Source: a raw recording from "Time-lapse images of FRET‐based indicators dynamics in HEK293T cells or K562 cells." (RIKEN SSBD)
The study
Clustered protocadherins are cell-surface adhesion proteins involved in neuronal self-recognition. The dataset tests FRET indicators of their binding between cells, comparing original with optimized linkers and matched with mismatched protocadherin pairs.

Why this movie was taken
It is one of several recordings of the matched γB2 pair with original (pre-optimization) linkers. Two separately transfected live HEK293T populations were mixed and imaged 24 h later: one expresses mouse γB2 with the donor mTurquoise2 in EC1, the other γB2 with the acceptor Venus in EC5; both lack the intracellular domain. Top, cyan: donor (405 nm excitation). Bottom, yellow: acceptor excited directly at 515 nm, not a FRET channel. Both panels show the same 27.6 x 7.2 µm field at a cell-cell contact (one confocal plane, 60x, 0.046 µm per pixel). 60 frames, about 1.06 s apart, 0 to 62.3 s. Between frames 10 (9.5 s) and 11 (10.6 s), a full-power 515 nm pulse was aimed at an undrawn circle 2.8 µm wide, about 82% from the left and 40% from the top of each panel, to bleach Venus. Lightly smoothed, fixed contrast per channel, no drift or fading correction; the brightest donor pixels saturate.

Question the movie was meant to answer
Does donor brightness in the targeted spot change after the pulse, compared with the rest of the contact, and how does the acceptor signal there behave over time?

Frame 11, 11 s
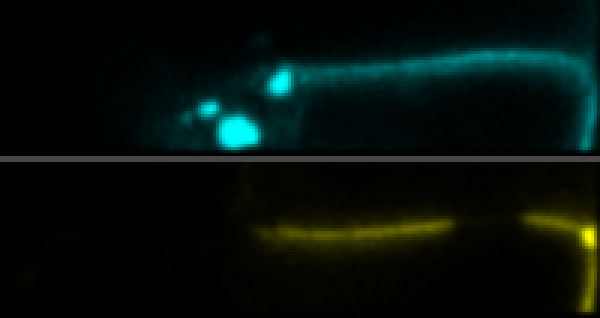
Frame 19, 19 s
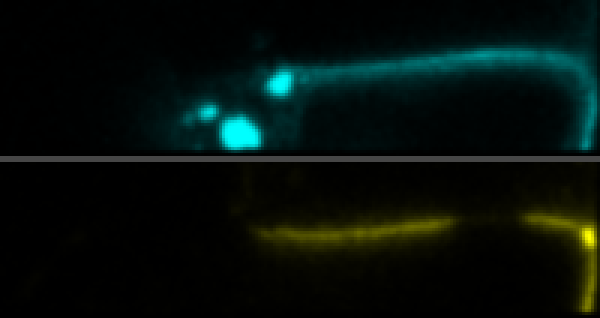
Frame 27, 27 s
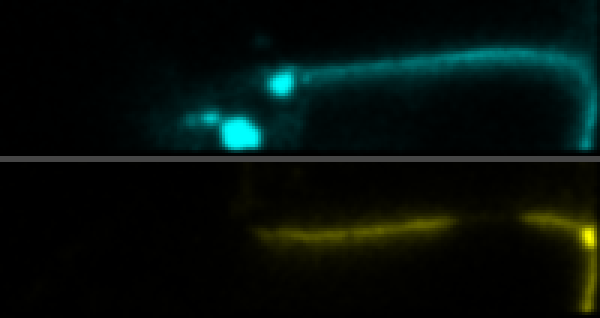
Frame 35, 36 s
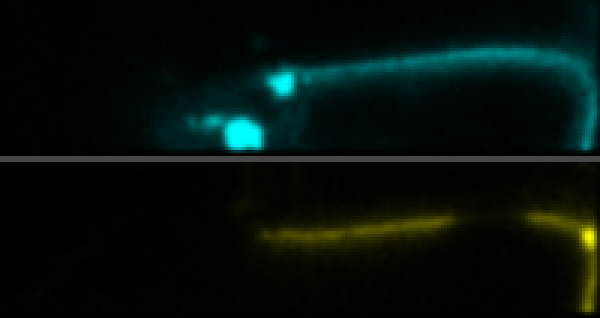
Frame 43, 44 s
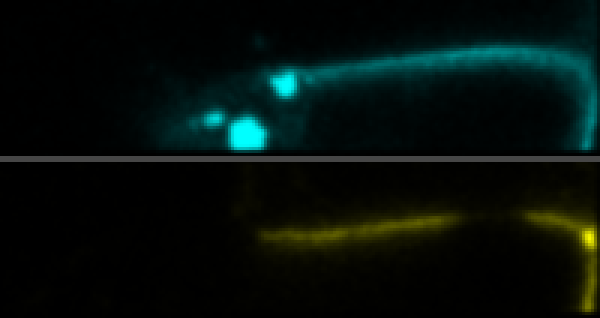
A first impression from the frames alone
Slow donor rise on the flanks is about what FRET predicts from gradual Venus fading, giving an internal check on the pulse. Seen, from the notes' measurements: flank Venus falls by about 30% over the movie while flank mTurquoise2 rises 3-4%. The pulse removes over 90% of Venus in the gap and the donor there rises 13-15%. Established: donor dequenching should scale with acceptor loss. Inference: with a transfer efficiency near 12-13% and a linear response, losing 30% of Venus should raise the donor by roughly 4%, close to what is seen. The flanks received mainly imaging light and stray light rather than the direct pulse, so this dose-response weakens, without excluding, the idea that the full-power pulse itself brightened the cyan protein. It could give a FRET estimate from the pulse-free part of each recording.

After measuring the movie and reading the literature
Slow donor brightening does not verify the pulse
Beside the bleached spot the donor dye brightens by about 3% as the acceptor slowly fades, which is the direction energy transfer predicts, but the amount matches the prediction clearly in none and within noise in only 3 of 6 recordings, so it is not a safe internal check on the bleaching pulse.

Untested first: the claim needs donor-only and mismatched contacts, and none was among the movies offered. Cause is therefore inferred.

In a matched γB2 contact, mTurquoise2 on one cell is dimmed by energy transfer to Venus on the other. Losing Venus should brighten the donor in proportion if each donor faces one acceptor. The first reader proposed that slow Venus fading beside the bleached spot gives such a titration, and so a check on the pulse.

The raw numbers are roughly right. On the main movie's flanks Venus ends at 0.72 and donor at 1.033; in the gap Venus falls to about 0.12 and donor jumps to 1.17 and stays. The gap predicts +5.4% on the flanks, so about 60% is seen; 7 of 7 blocks end above baseline. But the slow part shrinks from 3.7 to 1.8 to 0.8% (gap-corrected) as the window across the membrane widens, against 3.1% predicted, while the contact shifts by about 0.34 µm. Blocks losing more Venus do not brighten more (r = -0.43). Widening the window was one of the reader's own refutation tests: the rise is weakened, not abolished.

In the sister movies a raw slow rise repeats in 1 of 5. Corrected for gap drift, 3 of 5 rise clearly, 2 of 5 match in size, and 2 fail. For the reader's view: 23 of 28 blocks over six movies are positive. Against it: 19 of 28 fall below prediction and 12 of 28 below half. The two optimized contacts, where FRET is two to three times larger, should be clearest: they give +5.9 against +10.1% and +0.6 against +19.5%. Injected predicted rises are recovered, so the pipeline could see them. The correction is imperfect, since gap donor itself drifts by up to 12%. In the failing contact the donor line is broader and slightly further from Venus than in the gap; weaker pairing there is possible but untested.

A match would not be the check claimed. Venus photoconversion would also scale with Venus loss, and cyan proteins can brighten under yellow-excitation light, which flanks also receive. The paper's mismatched pairs, reported without FRET, are the stronger control.

The paper describes measuring the bleached region and background only. Stepwise acceptor bleaching with linear extrapolation is in print, as is its one-acceptor assumption; little is left as new.

Conclusion: the direction is supported in most blocks; the quantitative agreement is not reproducible, and the internal check is not supported. Single-plane focus changes could produce or hide part of it.

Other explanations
(1) Focus, tilt or membrane-supply drift alone in the main movie (about 20%). For: window dependence, patchiness, contact movement, strongest by vesicles, no ordering by Venus loss. Against: flat gap donor in the same contact; mostly positive sign across movies. (2) Clean linear FRET dose-response as claimed (about 10%). For: narrow-window main (3.1-3.7 vs 3.0%), 190222_03, 190222_01. Against: 190220_08, both optimized contacts, wide-window main. (3) Several acceptors per donor (concave response). Equal-rate model predicts +2.8% instead of +3.1% in main, +8.1 instead of +10.1% in Post_08 (seen +5.9) but +14.9% in Post_07 (seen +0.6): does not rescue it. (4) Venus photoconversion to a cyan species, or cyan photoactivation by yellow-excitation light (published for CFP and Cerulean, PMC3072413). The flank test cannot exclude either: photoconversion would scale with Venus loss, and flanks also receive 515 nm imaging light. Against them as main cause of the gap step: the paper reports no FRET in mismatched pairs, and the step here is larger in both optimized contacts (1.67, 1.44) than in the four original ones (1.16-1.19).

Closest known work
Nearest, opened: PMC2930004: APPL proteins; YFP bleached in 19 exposures, CFP dequenching regressed on percent YFP loss and extrapolated to 100%, citing Van Munster et al. 2005, 'FRET measurement by gradual acceptor photobleaching'. Same principle; left as different here is only the use of incidental imaging fade beside a spot, which works poorly. PMC2571114 (opened): AccPbFRET; states proportionality to available acceptor if bleaching is indiscriminate and there is not more than one acceptor per donor, and corrects donor bleaching and acceptor photoproduct. PMC3072413 (opened): CFP and Cerulean brighten 10-15% after yellow-excitation light without YFP; mTurquoise2 not seen in the passages read. PMC8160235 (opened, keyword passages): acceptor bleaching plus FLIM; no gradual titration in those passages. PMC8593154 (opened): source. PMC5607329 (not opened): acceptors for mTurquoise2.

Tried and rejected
Peak instead of integrated intensity (larger spread). Local background subtraction (main slow rise 3.6±1.5% raw, 4.2% corrected: favours the reader, but with the larger error). Spot-edge dose-response just after the pulse: the two edges follow different curves, so shape and registration confound it. Donor-only reference regions: Post_08 corner falls 12% but may move; 190222_03 haze rises; main left region holds moving saturated vesicles; none is a clean bleaching control, so the gap was used. Gap as drift reference is itself imperfect: focus is local, and it changes the sign of the flank result in 190222_03, Post_07 and Post_08. Venus-only membrane in Post_07: donor channel +0.3 grey level while Venus falls 16; nearby background also rises 0.2: no convincing photoconversion by imaging light. 190222_01 is weak: a bright saturated Venus cell limits it to two short stretches, and over its wider flank Venus rose before the pulse. DATA HANDLING: 8-bit, smoothed, fixed-contrast frames of one plane. No saturated or zero pixels in measured donor flanks; 0.8% saturated in the Post_07 gap, which would make its prediction too low, not too high. Single-plane imaging could produce part of the rise or hide it.

